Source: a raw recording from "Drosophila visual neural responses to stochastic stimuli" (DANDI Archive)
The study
The authors image neurons of the motion-detection circuit in the optic lobe of living Drosophila by two-photon microscopy while the flies view visual stimuli. They alter ion channel expression in single cell types to ask how the timing of excitatory and inhibitory inputs relates to the speed tuning of motion detection. Mi1 is an excitatory medulla input to the direction-selective, light-edge T4 cells.

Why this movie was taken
It is one of many recordings, from control flies and flies with RNAi against a channel in Mi1, made to measure response dynamics of individual cell types. This is a control female (Mi1_GC6f), no manipulation listed. One panel shows GCaMP6f in Mi1 neurons (brighter when calcium rises; 930 nm excitation). The clip is raw frames 949-1728 of 10105, 4 averaged per frame: 195 frames, about 0.31 s apart, 0 to 59.69 s, assuming 13 Hz (a file header says 3 Hz, taken as an error). Averaging hides faster changes. Frames appear already motion-corrected, so black margins and jumps can occur; bleaching is uncorrected. Contrast is fixed, with 1 px smoothing. Scale and stimulus times are not stored; horizontal stripes or uniform flicker are probably stray stimulus light. The clip was not chosen for content and may be uneventful.

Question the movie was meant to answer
Does calcium signal in control Mi1 neurons change during a session with visual stimuli, and if so where and with what time course?

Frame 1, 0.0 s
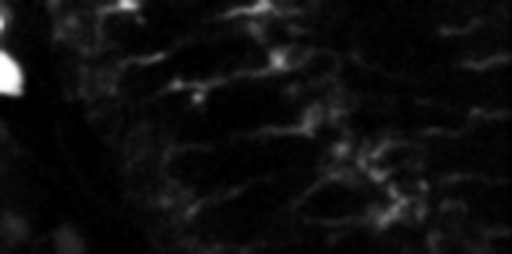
Mi1 neurons are columnar cells of the fly medulla, roughly one per visual column, so together they tile the visual field. In other work, light increments reduce glutamate release from L1 onto Mi1 dendrites in layers M1 and M5. Loss of GluClα throughout its expression pattern abolishes Mi1's ON responses, yet removing it from Mi1 alone does not, and the GABA receptor Rdl also contributes (PMC6845231). Mi1 is therefore probably excited by relief from several inhibitory inputs, not by one L1 synapse. Mi1 then depolarizes, calcium enters and its terminals release acetylcholine onto T4 dendrites in layer M10. T4 combines this fast excitation with spatially offset, differently timed inputs to compute the direction of moving light edges. How quickly Mi1 calcium rises and decays therefore bears on speed tuning, and this control fly supplies the unmanipulated reference.

Here GCaMP6f outlines several roughly parallel Mi1 neurites crossing the neuropil, joined to a slanting band of knotted, varicose arbors, probably the M5 layer. The fainter meshwork nearer the rounded profiles is probably the distal M1 arbors, and those profiles, one saturated and cut by the field edge, are probably somata in the medulla cortex. Neurites continuing past the band would then head toward M9/10.

Brightness differs between cells, but a single frame cannot separate calcium from indicator expression or how much of each neurite lies in the focal plane. This frame is thus a baseline for comparison, not evidence of rest or activity.

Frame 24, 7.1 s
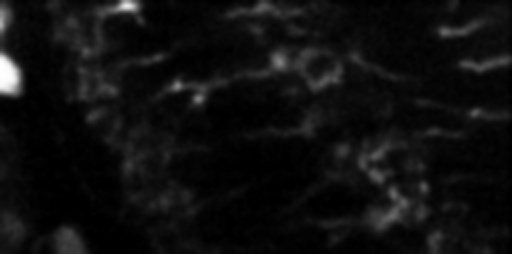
Individual Mi1 neurons are probably changing calcium on their own schedules, as expected if each column samples a different point of the visual scene. In the putative M5 band, a ring-shaped arbor, barely visible at first, brightens between about 1.8 and 3.1 s, peaks near 4 s and has eased to a little over half of that rise by 7.1 s. The arbor trailing from it brightens first, near 1.5 s, and fades by 5.8 s. Another nearby patch appears by 3.7 s and is dim again by 7.1 s, while part of the presumed M1 meshwork rises only from about 5 to 6 s. A neurite farther along the band flashes with its arbor at about 5 s for under a second. Meanwhile, neurites of other cells dim.

These opposite changes beside a nearly steady varicosity argue against bleaching or uniform stray light; a small local focus shift is harder to exclude. GCaMP6f usually decays within about a second, so the ring's seconds-long signal suggests sustained or repeated depolarization, perhaps from prolonged local brightening. In other work, Mi1 calcium peaks after light onset and settles to a plateau within 2 s of a 5 s flash (PMC6845231), so a single long brightening could hold it up. Without stimulus times, spontaneous activity remains possible.

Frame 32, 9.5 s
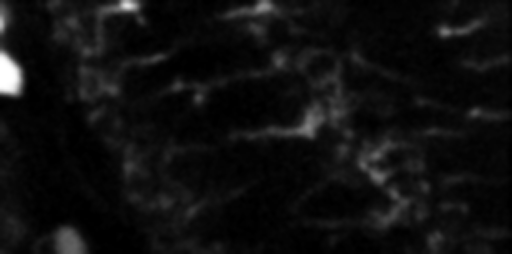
Calcium is falling in one Mi1 neuron while it rises in its neighbour. The knob next to the ring-shaped arbor, the neurite leading to it and that neurite's paired varicosities begin to fade at about 8.3 s. This shared decline suggests those three belong to one cell whose depolarization has ended. The ring stays bright until 8.6 s, then fades by 9.5 s, so it follows closely but a little later and may be a separate cell. The falls take about a second, near GCaMP6f's own decay, so calcium may have dropped faster.

The adjacent neurite and its branch in the putative M5 band brighten together between 7.4 and 8.0 s, dip slightly, then are brightest at 9.5 s. The arbor trailing from the ring returns from about 8.3 to 8.6 s and persists as the ring fades, so it probably belongs to another cell. Farther along, past the band, a neurite also dims. A soma in the cortex roughly doubles in brightness between 7.4 and 8.3 s and is falling by 9.5 s, probably a calcium transient in a cell body, though its arbor cannot be identified.

Because the neurites keep their shape and position, a focus shift is now less likely. Neighbouring columns probably received different luminance histories, though unknown stimulus timing leaves spontaneous activity possible.

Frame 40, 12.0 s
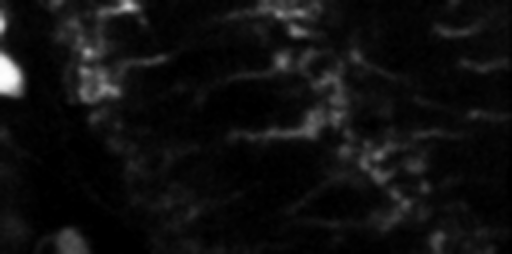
Calcium is rising in a small patch of presumed M1 arbors, probably the distal input tuft of one or a few Mi1 neurons whose column may have just brightened. The patch beside the saturated soma is dim at 9.8 s, clearly up by 10.5 s, climbs until about 11.7 s and is slightly lower at 12.0 s. Because neighbouring arbors keep their form during the first rise, calcium explains it better than focus. A neurite past the putative M5 band peaks earlier, near 10.8 s, and fades by 12.0 s, so it probably belongs to another cell.

The paired varicosities fade further by 10.5 s while the knob flashes in that frame, eases, and rises again toward 12.0 s, somewhat weakening my assignment of both to one cell. Near the band's end, another arbor brightens between 11.1 and 11.7 s. At 12.0 s, however, several arbors and neurites also change texture or outline, so a slight focus shift may contribute to these late changes. Stimulus-driven and spontaneous activity remain inseparable.

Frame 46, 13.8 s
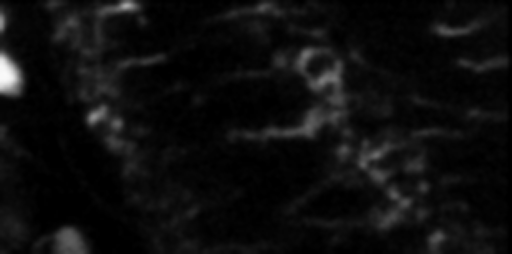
Activity is passing from one presumed M1 patch to its neighbour, probably because adjacent Mi1 columns are sampling adjacent points in the scene. The patch beside the saturated soma fades steadily from 12.0 s and is nearly dim by 13.5 s, a decay slow enough for GCaMP6f to blur a faster calcium fall. The next patch along the layer starts rising by 12.3 s, is bright by 12.6 to 12.9 s and stays bright, so the two overlap briefly. A passing edge could produce this order, but so could independent flicker or spontaneous activity.

In the putative M5 band, the ring brightens again by 12.6 s and holds, almost in step with the second M1 patch. They could be two arbors of one Mi1 cell, though no continuous neurite is traceable between them. The arbors beside the ring drop by 12.6 s, whereas the knob and its neurite fade mainly after 13.2 s, further separating the knob from the ring. Neurite outlines remain stable, favouring calcium over focus.

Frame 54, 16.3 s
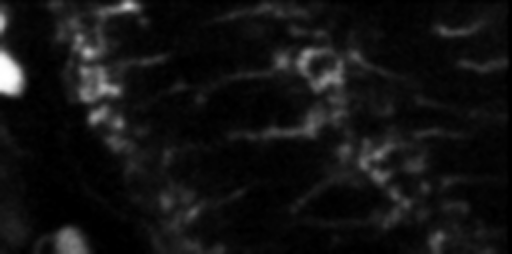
The first M1 patch, beside the saturated soma, has become active again while its neighbour stays active, so both columns are now signalling together. Calcium in the first patch rises slightly by 14.2 s, steeply by 14.8 s, then more slowly to 16.3 s. That overlap weakens my earlier idea of activity passing one way along the layer, and fits independent luminance histories or spontaneous activity better.

The knob beside the ring and the thin neurite running from it toward this patch brighten over the same period. They could be one Mi1 cell, with its M1 tuft and M5 arbor sharing a depolarization, but the knob was bright for the first 8 s while this patch was near its lowest level, so the pairing is weak. The ring and second patch stay bright together, supporting their tentative pairing.

Response lengths differ: an arbor beyond the ring brightens by 15.1 s and is dim by 16.0 s, close to GCaMP6f's own decay. A distal neurite dims by 14.8 s and recovers by 16.0 s, while another M1 patch farther along rises from 15.4 s. Stable outlines favour calcium over focus.

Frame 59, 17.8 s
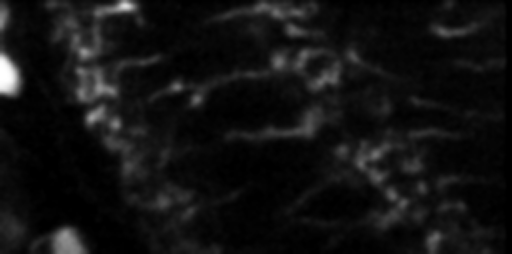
Calcium in the ring's Mi1 cell is partly falling, while other arbors in the putative M5 band become active. The ring dims between 16.6 and 16.9 s, then holds an intermediate level, probably because the depolarization weakened rather than ended. The arbors trailing from it fade over the same period, while those toward the near end of the band brighten by 16.9 s, so bleaching cannot explain the pattern.

The first M1 patch also falls by 16.9 to 17.2 s and partly recovers by 17.8 s, but the second stays bright as the ring dims, which weakens my pairing of ring and second patch. The knob stays bright through the first patch's dip, making that pairing less certain too. A patch farther along M1 rises by 16.9 s.

The paired varicosities and their neurite brighten mainly from 17.5 s, later than the knob. That could be a new calcium rise, but a small tissue shift at 17.8 s leaves some focus contribution possible there.

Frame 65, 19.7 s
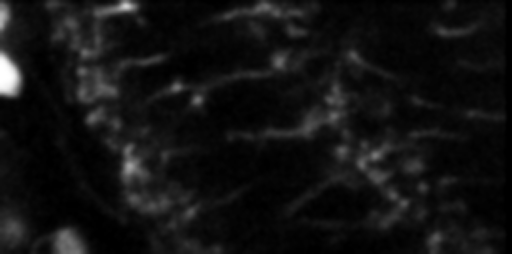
Calcium in the ring's Mi1 cell now falls close to baseline, so the depolarization that had only weakened earlier has probably ended. The ring is still bright at 18.2 s, dims by 18.5 s, and is nearly gone by 19.4 s, a decline about as slow as GCaMP6f itself. The arbor trailing from it rises from 18.5 s and keeps strengthening, repeating their exchange near 9 s and supporting their assignment to different cells.

In presumed M1, the patch beside the saturated soma brightens until about 18.5 s, then fades, most sharply by 19.7 s. Its neighbour weakens too, while a patch farther along rises from 18.5 s to about 19.4 s. That patch and the trailing arbor rise together and could share a cell, though no continuous neurite links them. The knob stays bright as the first patch falls, further weakening that pairing.

A distal neurite past the band also brightens from 19.1 s. Stable outlines and opposite changes favour column-specific calcium over focus, but its visual or spontaneous origin remains unknown.

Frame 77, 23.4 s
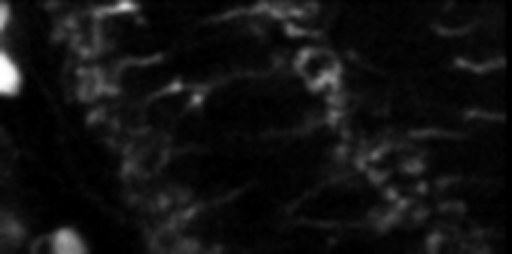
The ring's Mi1 cell has depolarized again after about three seconds near baseline. Its calcium climbs steeply between 22.2 and 22.8 s and the whole ring is lit by 23.4 s, a fast onset consistent with a sudden release from inhibition, as after local brightening.

The arbor trailing from the ring fades by 20.9 to 21.5 s with the neurite feeding it, but then rises with the ring while that neurite stays dim. I therefore correct my assignment of the whole trailing arbor to another cell: arbors of at least two cells probably overlap there. The knob stays bright until 21.5 s and fades as the ring rises, again separating those two.

In presumed M1, the patch beside the saturated soma peaks near 22.2 s and is falling by 23.4 s. The farther patch outlasts the trailing arbor, fading mainly after 21.5 s, which weakens their pairing. A distal neurite past the band rises by 20.9 s and stays bright. Stable neighbouring outlines favour calcium over focus.

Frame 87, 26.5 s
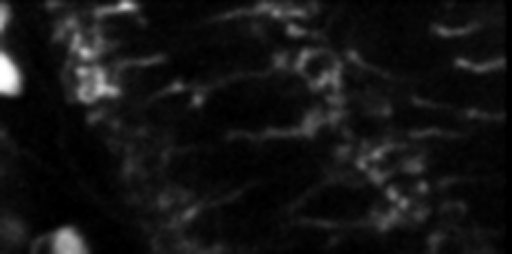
Two Mi1 signals switch on at different times here, again probably reflecting separate luminance histories in their columns. The neurite feeding the arbor that trails from the ring rises from 24.0 s and is clearly lit by 24.3 s, together with the arbor where it enters the putative M5 band. A thin neurite past the band appears at about the same time, so it could be this cell's continuation toward M9/10, though no link is traceable. This rise, while the ring is already bright, supports overlapping arbors of at least two cells.

The presumed M1 patch beside the saturated soma finishes falling by 24.0 s, stays at a reduced level, then jumps between 25.2 and 25.5 s and holds. An adjoining M1 tuft brightens with it, while the farther M1 meshwork fades. The knob recovers clearly only by 26.5 s, so its pairing with the patch stays uncertain. The ring varies only slightly around its plateau, so its depolarization is probably sustained or renewed throughout. Stable outlines favour calcium over focus.

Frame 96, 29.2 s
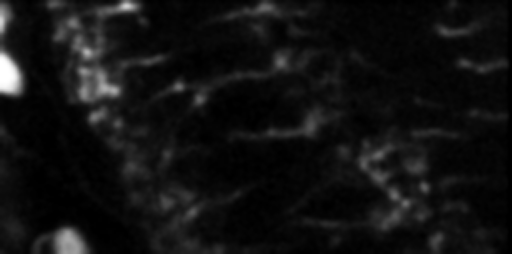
The ring's Mi1 cell is ending a depolarization of about six seconds. Its calcium holds on its plateau until about 28.0 s, is clearly lower at 28.3 s and is near baseline by 28.9 to 29.2 s. GCaMP6f's own decay could account for much of that fall, so the input may have stopped more abruptly. The part of the trailing arbor next to the ring fades with it, while the part where its neurite enters stays lit, which strengthens the idea that two cells' arbors overlap there.

The knob stays bright as the ring disappears, and its neurite brightens from about 26.8 s into a continuous process reaching the paired varicosities. That revives my first assignment of knob and varicosities to one cell, which I had doubted at 12.0 s. The presumed M1 patch beside the saturated soma also stays active, compatible with pairing to the knob but not proof.

A thin neurite just past the ring dims by 27.7 s, before the ring, so it may belong to another cell. Stable outlines again favour calcium over focus.

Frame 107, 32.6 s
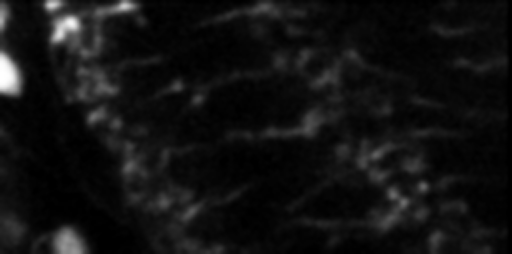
Activity in presumed M1 is shifting between Mi1 columns. A tuft farther along the layer, away from the fainter meshwork, switches on between 30.8 and 31.4 s and stays bright, a steep onset that fits release from inhibition. The patch beside the saturated soma fluctuates until about 31.7 s and falls clearly by 32.6 s, ending an active period of roughly seven seconds.

The knob and its neurite dim, mainly after 31.7 s, while the paired varicosities dim only slightly, so their assignment to one Mi1 cell gains modest support. As the knob fades, the ring partly relights at 32.3 s and is already easing at 32.6 s, probably a brief, weak depolarization. The trailing arbor shows its own rise near 30 s beside a dark ring, again separating parts of it from the ring's cell.

Arbors near the band's end flash at 31.4 s and fade by 32.6 s. A distal neurite and another M1 spot dip at about 31.4 s, so a slight focus shift may contribute to the flash, but hardly to the tuft's sustained rise. Visual or spontaneous origin remains undetermined.

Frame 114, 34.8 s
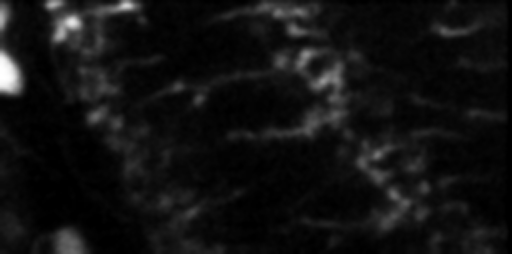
The ring's Mi1 cell has depolarized again, about five seconds after its last long active period. Its calcium jumps between 33.2 and 33.8 s, then holds or climbs slightly to 34.8 s, an onset that fits sudden release from inhibition. The weak, brief event near 32.3 s was separate, because that signal had fallen back by 33.2 s. The trailing arbor beside the ring more than doubles with it while the neurite entering farther along rises only modestly, in keeping with two overlapping cells.

The thin neurite just past the ring is fading before the ring lights, is dim at 33.2 to 33.5 s, and recovers by 34.8 s while the ring is still bright, so its timing neither follows nor opposes the ring's. Arbors near the band's end switch on at 34.5 s, as the knob begins to recover. By 34.8 s the knob's neurite is brighter too, but the presumed M1 patch beside the saturated soma weakens, counting against their pairing.

A distal neurite brightens by 33.8 s. Stable outlines favour calcium over focus, though its trigger remains unknown.

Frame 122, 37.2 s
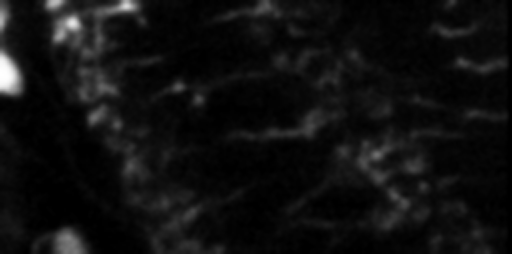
The ring's Mi1 cell has ended a shorter depolarization, about three seconds against roughly six last time, so response length is not a fixed property of this cell and probably follows its changing input. Its calcium holds until 36.0 s, eases by 36.3 s, then falls steeply to near baseline by 37.2 s. The adjoining trailing arbor fades too, while the neurite entering farther along stays lit, again fitting two overlapping cells.

Arbors near the band's end are already off by 35.7 s, a brief event. The knob, its neurite and the varicosities strengthen by 35.7 s and fade mainly by 37.2 s, supporting one cell. The presumed M1 patch beside the saturated soma instead recovers and stays active, further weakening its pairing with the knob.

Between 35.1 and 35.7 s, a distal neurite past the band switches on, as do a farther M1 patch and an oblique neurite toward the band. The last two may share a cell, though no link is traceable. Stable outlines favour calcium over focus.

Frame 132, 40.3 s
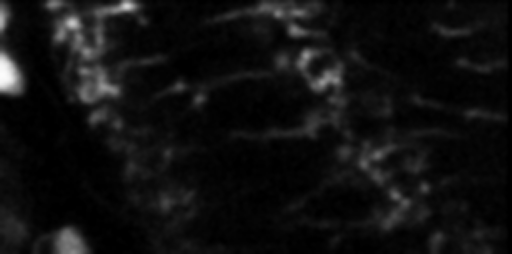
The ring's Mi1 cell has depolarized again after about three seconds near baseline. Its calcium is still low at 40.0 s, yet the whole ring is lit at 40.3 s. This abrupt onset again fits sudden release from inhibition. The adjoining part of the trailing arbor rises with it while the neurite entering farther along is weaker than at 39.4 s, keeping those two cells separate.

The presumed M1 patch beside the saturated soma brightens by 40.0 s, just before the ring, and the knob is already recovering at 39.7 to 40.0 s; the varicosities recover only at 40.3 s after fading. Near 38 s the patch, its neighbour and the knob also rise briefly together while the ring stays dark. Patch and knob are thus in step twice here, which keeps their pairing possible but does not prove it. Arbors near the band's end come on earlier, from 38.8 s, and hold, unlike their previous brief event.

The farther M1 patch and the oblique neurite, which switched on together near 35.5 s, both fade mainly between 38.2 and 39.4 s. A shared rise and fall strengthens their assignment to one cell, though neighbouring columns with similar input could do the same.

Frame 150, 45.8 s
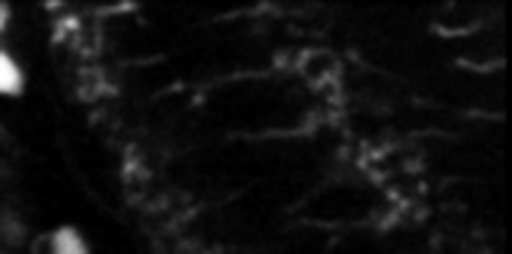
The ring's Mi1 cell stays active but at a reduced and uneven level, which suggests a weakening or interrupted input. Its calcium is high through 41.2 s, steps down by 41.8 s, dips near 43.4 s, recovers briefly at 44.3 s and eases again by 45.8 s, far slower than GCaMP6f decay alone. The presumed M1 patch beside the saturated soma also declines, until about 43.4 s, but it rose just before the ring and shows little of the ring's recovery, so a shared cell is unlikely. Arbors near the band's end dim too and are nearly off by 44.0 s.

The knob falls by 41.5 s and brightens again at 42.5 s as the ring holds its lower level. Its neurite dips and recovers with it, and knob, neurite and varicosities all peak near 44.0 to 44.3 s, again fitting one cell and arguing against bleaching. Several other structures brighten at 44.3 s, so a slight focus shift may add to that peak.

Farther along M1, the tuft that switched on near 31 s keeps dimming slowly, much more slowly than GCaMP6f decays. From about 44.0 s an oblique neurite and the arbors at its base appear, probably the pair active earlier, while an adjacent tuft rises clearly by 45.8 s. Stable outlines otherwise favour calcium over focus, but the trigger remains unknown.

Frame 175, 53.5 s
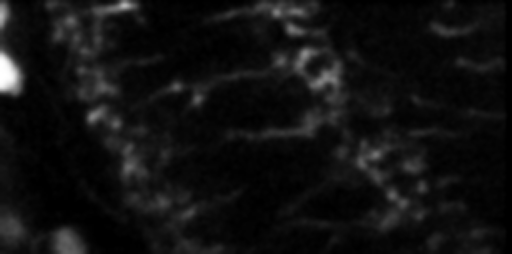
The ring's Mi1 cell switches off and then depolarizes again. Its reduced calcium recovers from 46.5 s and is strong at 48.0 s, then falls from 48.3 s and is nearly dark by 49.2 s. It is still dark at 52.0 s and clearly lit by 52.3 s, consistent with sudden release from inhibition. Arbors near the band's end come on by 46.5 s, then go off with the ring and return just before it, so their columns may have had similar luminance histories.

The trailing arbor is weak at 47.1 s beside a bright ring and lit at 50.8 to 51.1 s beside a dark one, supporting a second, overlapping cell. The knob also goes dark but returns only by 52.9 s, again lagging the ring. The thin neurite past the ring outlasts it, then fades.

In presumed M1, the patch beside the saturated soma brightens at 46.2 s, then keeps only a weak signal with a small rise near 51 s while the ring is dark, weakening their pairing. A farther patch is quiet from 47.1 s and back by 52.3 s, with an intervening tuft strongest near 53.2 s. Another soma dims from about 48.5 s and has lost more than half its brightness by 53.5 s, by falling calcium or slight focus drift.

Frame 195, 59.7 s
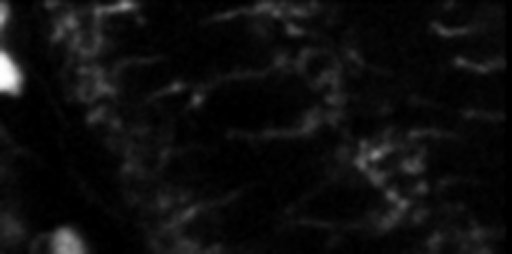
The ring's Mi1 cell ends a depolarization of about seven seconds as the clip closes. Its calcium stays high, easing only slightly, through 59.1 s and has lost most of its rise by 59.7 s, about as fast as GCaMP6f can report an input stopping. The lower trailing arbor is dark at 58.8 s beside a lit ring, then partly returns as the ring fades, again supporting two overlapping cells.

Arbors near the band's end switch off by 56.6 s and return by 58.8 s while the ring stays lit, so the similar luminance histories I proposed did not last. The knob fades with the ring while the varicosities hold their level, weakening their assignment to one cell.

In presumed M1, the farther patch relights briefly at 55.7 to 56.3 s and fades by 57.5 s, and the intervening tuft falls from about 58 s. A distal neurite brightens near 57.5 s, and a thin one nearer the band fades at the end. The soma that had been dimming reaches its lowest level near 54.2 s and then doubles in brightness by 59.1 s beside a steady saturated one, while a third soma slowly dims. This reversal argues against simple bleaching or one-way drift, leaving calcium or a local focus change possible.

Over the minute, control Mi1 calcium thus changed repeatedly, locally and for seconds at a time; without stimulus times, visual drive remains unproven.

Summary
Mi1 neurons each serve about one medulla column. In other work, light increments reduce L1's glutamate release onto Mi1, but Mi1's ON responses survive loss of GluClα in Mi1 alone, and the GABA receptor Rdl also contributes (PMC6845231), so relief from inhibition probably reaches Mi1 by several routes. Depolarized Mi1 cells excite T4, and GCaMP6f reports the accompanying calcium. Here, signalling was a changing mosaic: neighbouring Mi1 arbors rose and fell on largely separate schedules while neurite outlines stayed mostly stable.

The clearest cell, whose ring-shaped arbor lies in the putative M5 band, had six main active periods: about 2.4 to 9, 12 to 19, 22.7 to 28.4, 33.5 to 36.6, 40 to 48.5 and 52 to 59 s, plus a weak, brief one near 32 s. Onsets from the third period on took one or two frames, while the first two took about a second. Most periods ended over about a second, near the indicator's own decay, although the 40 s period eased and recovered before ending. The knob beside the ring was often out of step with it, bright at 0 s and again as the ring faded near 29 s. Presumed M1 activity also moved among patches. One M1 tuft switched on near 31 s and took until about 49 s to return to its earlier level. One soma brightened and dimmed several times. Layer names and most links between arbors remain tentative.

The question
The movie answers this partly. Calcium signal clearly changed in control Mi1 neurons, locally in arbors and neurites of the presumed M1 and M5 layers and beyond the band. The ring is nearly absent at 0 s, bright at 13.8 and 26.5 s, and near baseline at 37.2 and 59.7 s; different M1 patches stand out at 13.8, 26.5 and 37.2 s. Active periods lasted from under one to about nine seconds, with slower changes in the M1 tuft and a soma. Opposite changes in neighbours argue against bleaching or uniform stray light, and stable outlines make focus an unlikely main cause, though slow focus drift could add to the tuft and soma changes. This mosaic is not the only control pattern: in a clip from another control fly, much of the field rose together about every 10 s, and another clip with this subject id showed mainly one shared rise. Stimulus type, plane or state could explain the difference. Without stimulus times, visual drive, latency and speed tuning cannot be determined. Averaging and GCaMP6f hide faster kinetics, and all durations depend on the assumed 13 Hz.

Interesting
1. The ring's silent gaps were fairly similar, about 3 to 5 s, while its active periods ranged from about 3 to 8.5 s. Most onsets came 10 to 12 s apart, with one after 6.6 s, and another control fly brightened about every 10 s. This could reflect stimulus structure or a recovery process in the circuit. Low confidence, with only five gaps from one cell. Test with stimulus-aligned traces and recordings in constant light or darkness.

2. The ring's calcium often held for seconds before falling. In other work, Mi1 calcium settles to a plateau during a 5 s flash (PMC6845231), so one prolonged input could suffice; repeated input or indicator saturation are alternatives. Moderate confidence in the plateaus, low in the cause. Test with light steps of set duration, voltage imaging and a lower-affinity indicator.

3. The arbor trailing from the ring changed in parts: near 29 s its portion beside the ring faded while the portion where a neurite enters stayed lit. Two Mi1 cells may overlap in M5, or one cell may have semi-independent compartments. Moderate confidence in the split, with two cells more likely. Test with sparse or multicolour labelling, volumetric imaging and receptive-field mapping of each part.

